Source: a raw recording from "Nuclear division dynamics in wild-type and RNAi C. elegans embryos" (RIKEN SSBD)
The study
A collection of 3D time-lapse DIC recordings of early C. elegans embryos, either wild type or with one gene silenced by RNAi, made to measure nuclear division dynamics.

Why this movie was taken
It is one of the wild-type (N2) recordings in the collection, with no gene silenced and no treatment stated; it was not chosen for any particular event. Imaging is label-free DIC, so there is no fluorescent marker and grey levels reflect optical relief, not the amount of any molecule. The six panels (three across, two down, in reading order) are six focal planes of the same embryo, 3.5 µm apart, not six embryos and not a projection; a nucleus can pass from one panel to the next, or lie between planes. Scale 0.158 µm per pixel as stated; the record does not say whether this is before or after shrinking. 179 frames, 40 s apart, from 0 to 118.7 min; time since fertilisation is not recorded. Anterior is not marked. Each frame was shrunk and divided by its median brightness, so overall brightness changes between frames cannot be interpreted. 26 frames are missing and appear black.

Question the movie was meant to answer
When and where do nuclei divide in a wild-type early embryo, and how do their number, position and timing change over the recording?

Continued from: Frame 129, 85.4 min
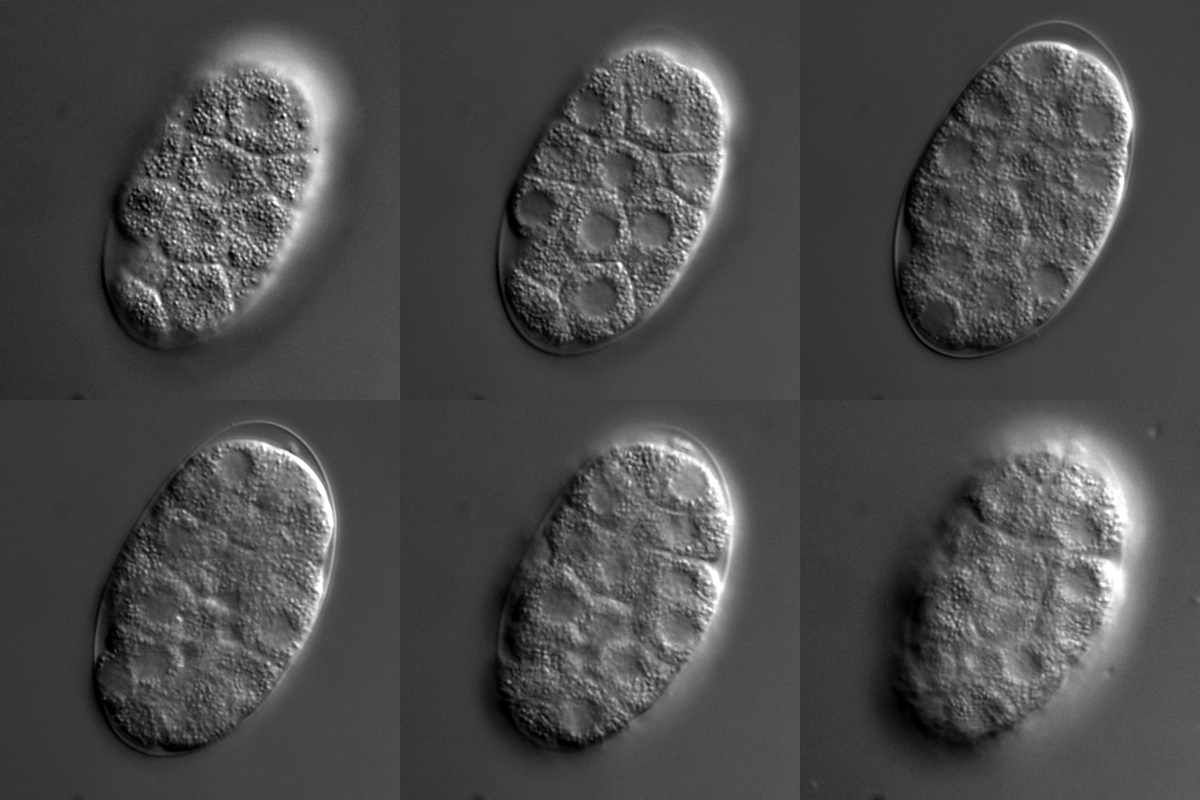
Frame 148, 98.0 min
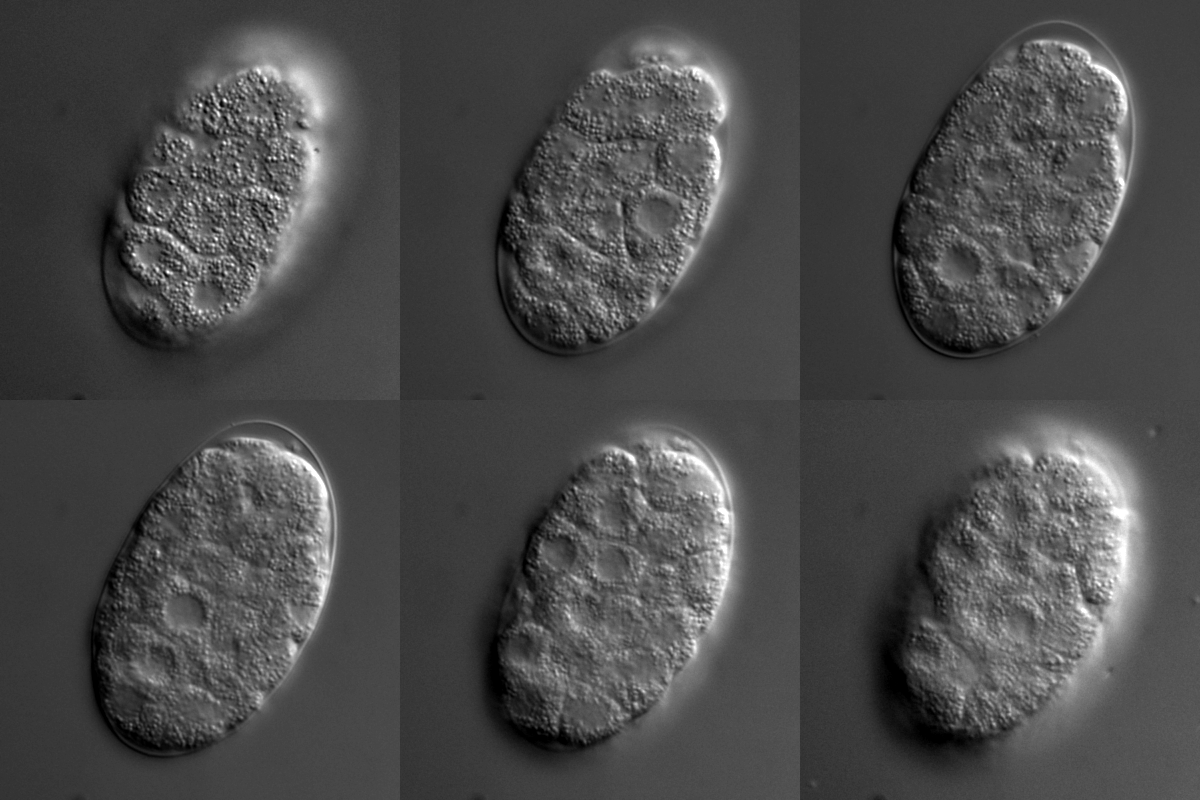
The embryo divides Ca and Cp, then sends most of its 16 AB cells into mitosis nearly together, while its probable endoderm precursors move inside. The two posterior nuclei assigned to Ca and Cp lose their round outlines around 89.4–91 min. By 92.0–92.7 new borders subdivide this region, taking the embryo to about 28 cells, and small posterior nuclei at 94–98 fit reformed C daughters.

Most AB nuclei stay round at 92–94 min, then fade between about 95 and 98. By 98.0 anterior and lateral cells contain irregular granule-poor areas and bulge apart at new clefts, consistent with rounding, anaphase and early cytokinesis. One nucleus on the upper, dorsal side, probably also AB, is still crisp, so the round is no longer fully synchronous. This cycle lasts roughly 27 min, against 19–20 before. In other work, cycle length in this embryo rises as cells become smaller (PMC4309120).

The nuclei traced to Ea and Ep stay round throughout, as do several deep ones that are probably MS granddaughters. Ea's nucleus moves from 10–12 to about 15 µm from the ventral surface by 93–98 min, close to the embryo's middle, and Ep's reaches about 12–13 µm; from 92.7 min small cells lie ventral to Ep in the same plane. This is the expected ingression of the gut precursors, in other work driven by contraction of their apical actomyosin while neighbours extend over them (PMC3583717). Neither myosin nor those extensions can be seen here.

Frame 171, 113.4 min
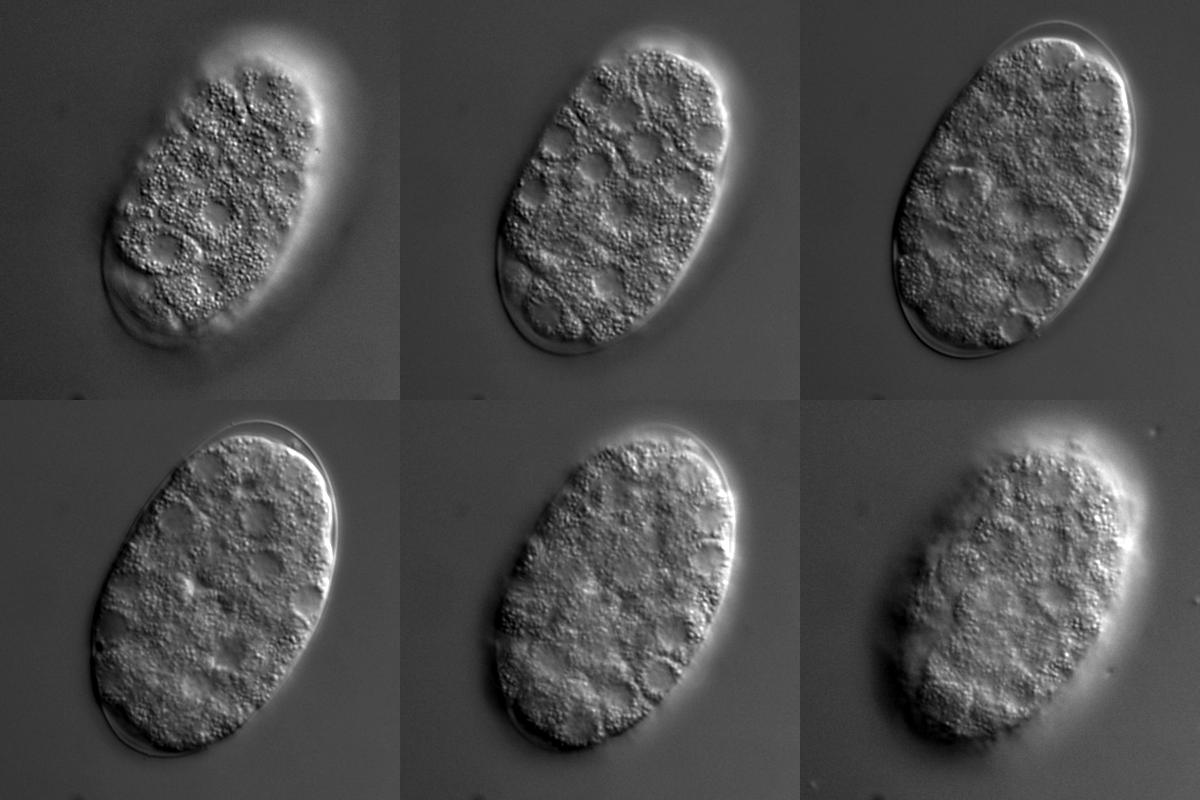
The AB lineage finishes its fifth round of division and returns to interphase, then the probable Ea and Ep divide and the MS granddaughters enter mitosis. Small clear nuclei appear in many anterior and lateral cells by 100.7 min, then round up and swell through 103.4–105.4. The lagging dorsal AB nucleus loses its outline only around 101–103, a few minutes behind the rest. Clefts between these cells close into broad contacts over the same minutes, again fitting cortical relaxation and adhesion. AB nuclei remain outlined at 113.4 min, about 17 min after most broke down.

The two large internal nuclei traced to Ea and Ep blur at about 106 min and are lost by 107–109, some 47 min after E's own breakdown and more than twice MSa and MSp's cycle. In other work WEE-1.1 prolongs this cycle to about 42 min (PMC4152275); here too the division follows internalisation. Rounded nuclei appear beside these sites by 111–112, as expected for their daughters.

Several deep anterior nuclei that stayed round through AB mitosis are lost at about 109–111, leaving broad clearings and new borders by 111–113. These are probably MS granddaughters dividing after a cycle of about 30 min. If all AB and E cells divided, the embryo holds about 46 cells, with MS adding more.

A large posterior nucleus in the uppermost plane stays round. It lies where Ca's daughters formed, so it is probably a C granddaughter that has not yet divided.

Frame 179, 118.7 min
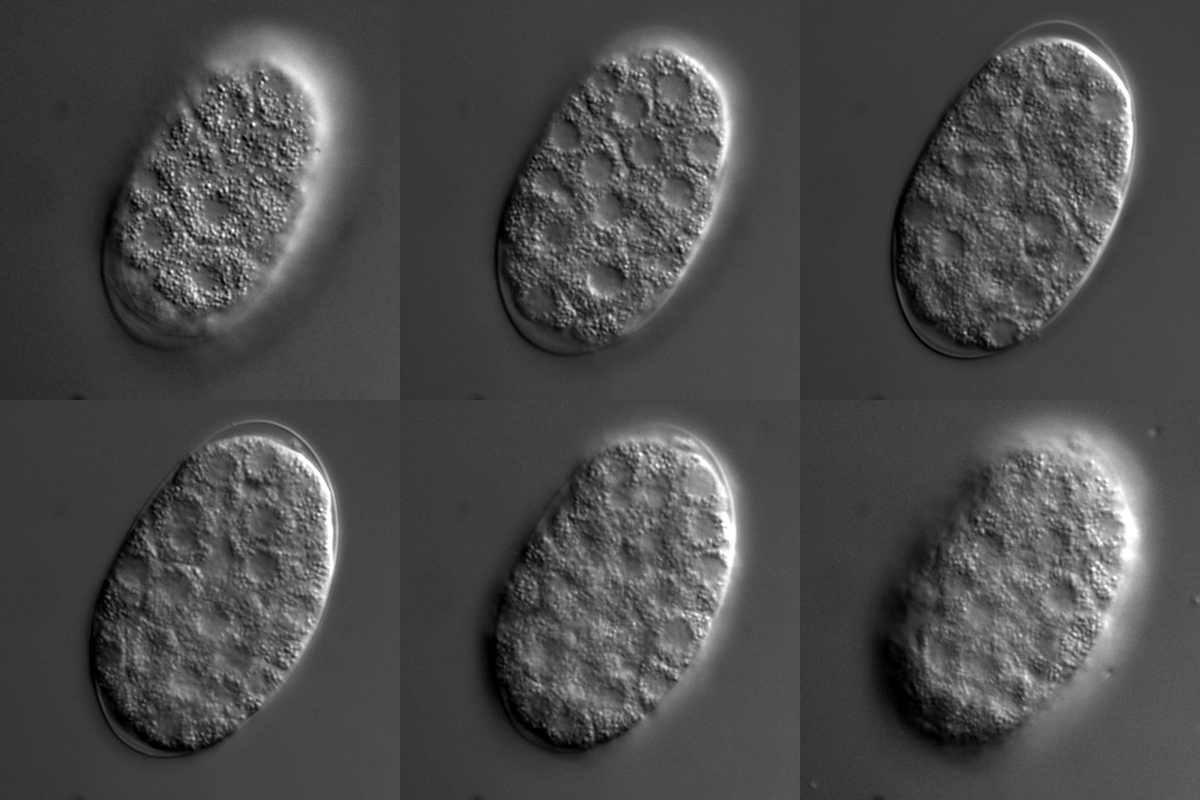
The deep cells, probably MS granddaughters, complete their division, while the AB cells stay in interphase to the end of the recording. In the middle planes, clefts still open at 113.4–115.4 min close by about 116.7. New small clear areas, probably reforming nuclei, lie around them by 118.7, which favours mitotic exit over movement between planes. A lobe bulging from the deepest side at 114.0 also flattens, perhaps through post-mitotic relaxation. If every AB cell, both E daughters and all four MS granddaughters divided, the embryo has about 50 cells, but crowding prevents a direct count.

AB nuclei are large and round in the second plane, nearly 23 min after the last breakdown began, with no new synchronous entry. Successive AB cycles of about 15, 16, 20 and 27 min therefore show progressive slowing.

The large posterior nucleus in the uppermost planes stays round to the end. As a probable C granddaughter born at about 92 min, it has been undivided for some 26 min, so the C lineage too is slowing and remains out of step with AB and MS.

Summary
The embryo divides a fixed volume of cytoplasm without growing, using asymmetric divisions to create lineages with their own clocks and neighbours. The zygote's pronuclei meet at 0 min and lose their envelopes by 4.0; off-centre cleavage then gives a larger AB and smaller P1. AB enters mitosis first, and its spindle skews within the shell. P1 follows, and by 24.7 min four cells form a diamond that places ABp, but not ABa, against P2.

At about 35 min the AB cells divide left–right with a tilt that sets up chirality, then EMS and P2 divide, giving eight cells by 46.7 min. AB descendants divide nearly together again around 52, 71 and 98 min. MS, E and C divide between them, at about 58–66 min, and P3 probably near 70. From about 75 to 98 min the nuclei traced to Ea and Ep move inward from the ventral side, the probable start of gastrulation, and they divide only after about 106 min. The embryo ends with perhaps 46–50 cells and the AB nuclei in interphase. PAR polarity, cortical flow and pulling, Notch and Wnt explain this pattern in other work; none is visible here.

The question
The movie answers it clearly to eight cells, partly afterwards. Nuclear outlines vanish in AB at about 18–19 min, P1 at 21, ABa and ABp by 33–35, EMS at 39 and P2 at 42–43. Later AB losses begin near 49, 68 and 95 min, so AB cycles lengthen from about 15 to 16, 20 and 27 min, and in the last round one probable AB cell lags by several minutes. MS descendants trail AB by a growing interval, roughly 8, 10–12 and then 13–15 min. The probable Ea and Ep take about 47 min from E's breakdown to their own, against roughly 21 for MSa and MSp. Division sites are clear at 24.7 and 46.7 min, and the probable MS and C divisions can be followed to 64.7–71.4. Crowded nuclei, 3.5 µm planes and missing frames make many later identities and the final count estimates.

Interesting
P1's nucleus moves about 5 µm posteriorly after division and returns about as far before mitosis (10–20 min). P2's moves 4–5 µm posteriorly but has returned only 2–3 µm by 35 min. This may be a recurring germline positioning programme. I am confident of the movement, not its cause. Labelled centrosomes, GPR-1/2 RNAi and laser cutting of microtubules would test it.

The Ea nucleus passes from about 5 to 15 µm below the ventral surface, and Ep's from about 7 to 13 µm, while a ventral AB nucleus followed at 77–93 min shows no inward trend. I am fairly sure this is ingression, but cannot separate nuclei sinking inside cells from the cells themselves leaving the surface. Labelled membranes and myosin, with WEE-1.1 loss to shorten the cycle, would show whether internalisation needs the long interphase.

Clefts open between AB descendants during mitosis and close into broad contacts afterwards (52–56, 71–85 and 98–105 min). Cyclic tension and adhesion could briefly reduce signalling contacts. The link to mitosis is fairly strong, though one anterior cleft deepened before it, around 65 min. Imaging myosin, HMR-1/cadherin and membranes together, then delaying AB mitosis, would test this.

The embryo seems to roll about its long axis near 50 min and partly reverse by 53. Mitotic shape changes or chiral cortical flow could drive it. I am only moderately sure, because the planes are coarse. Full-volume membrane imaging with and without the eggshell, plus perturbing chiral flow, would separate these possibilities.

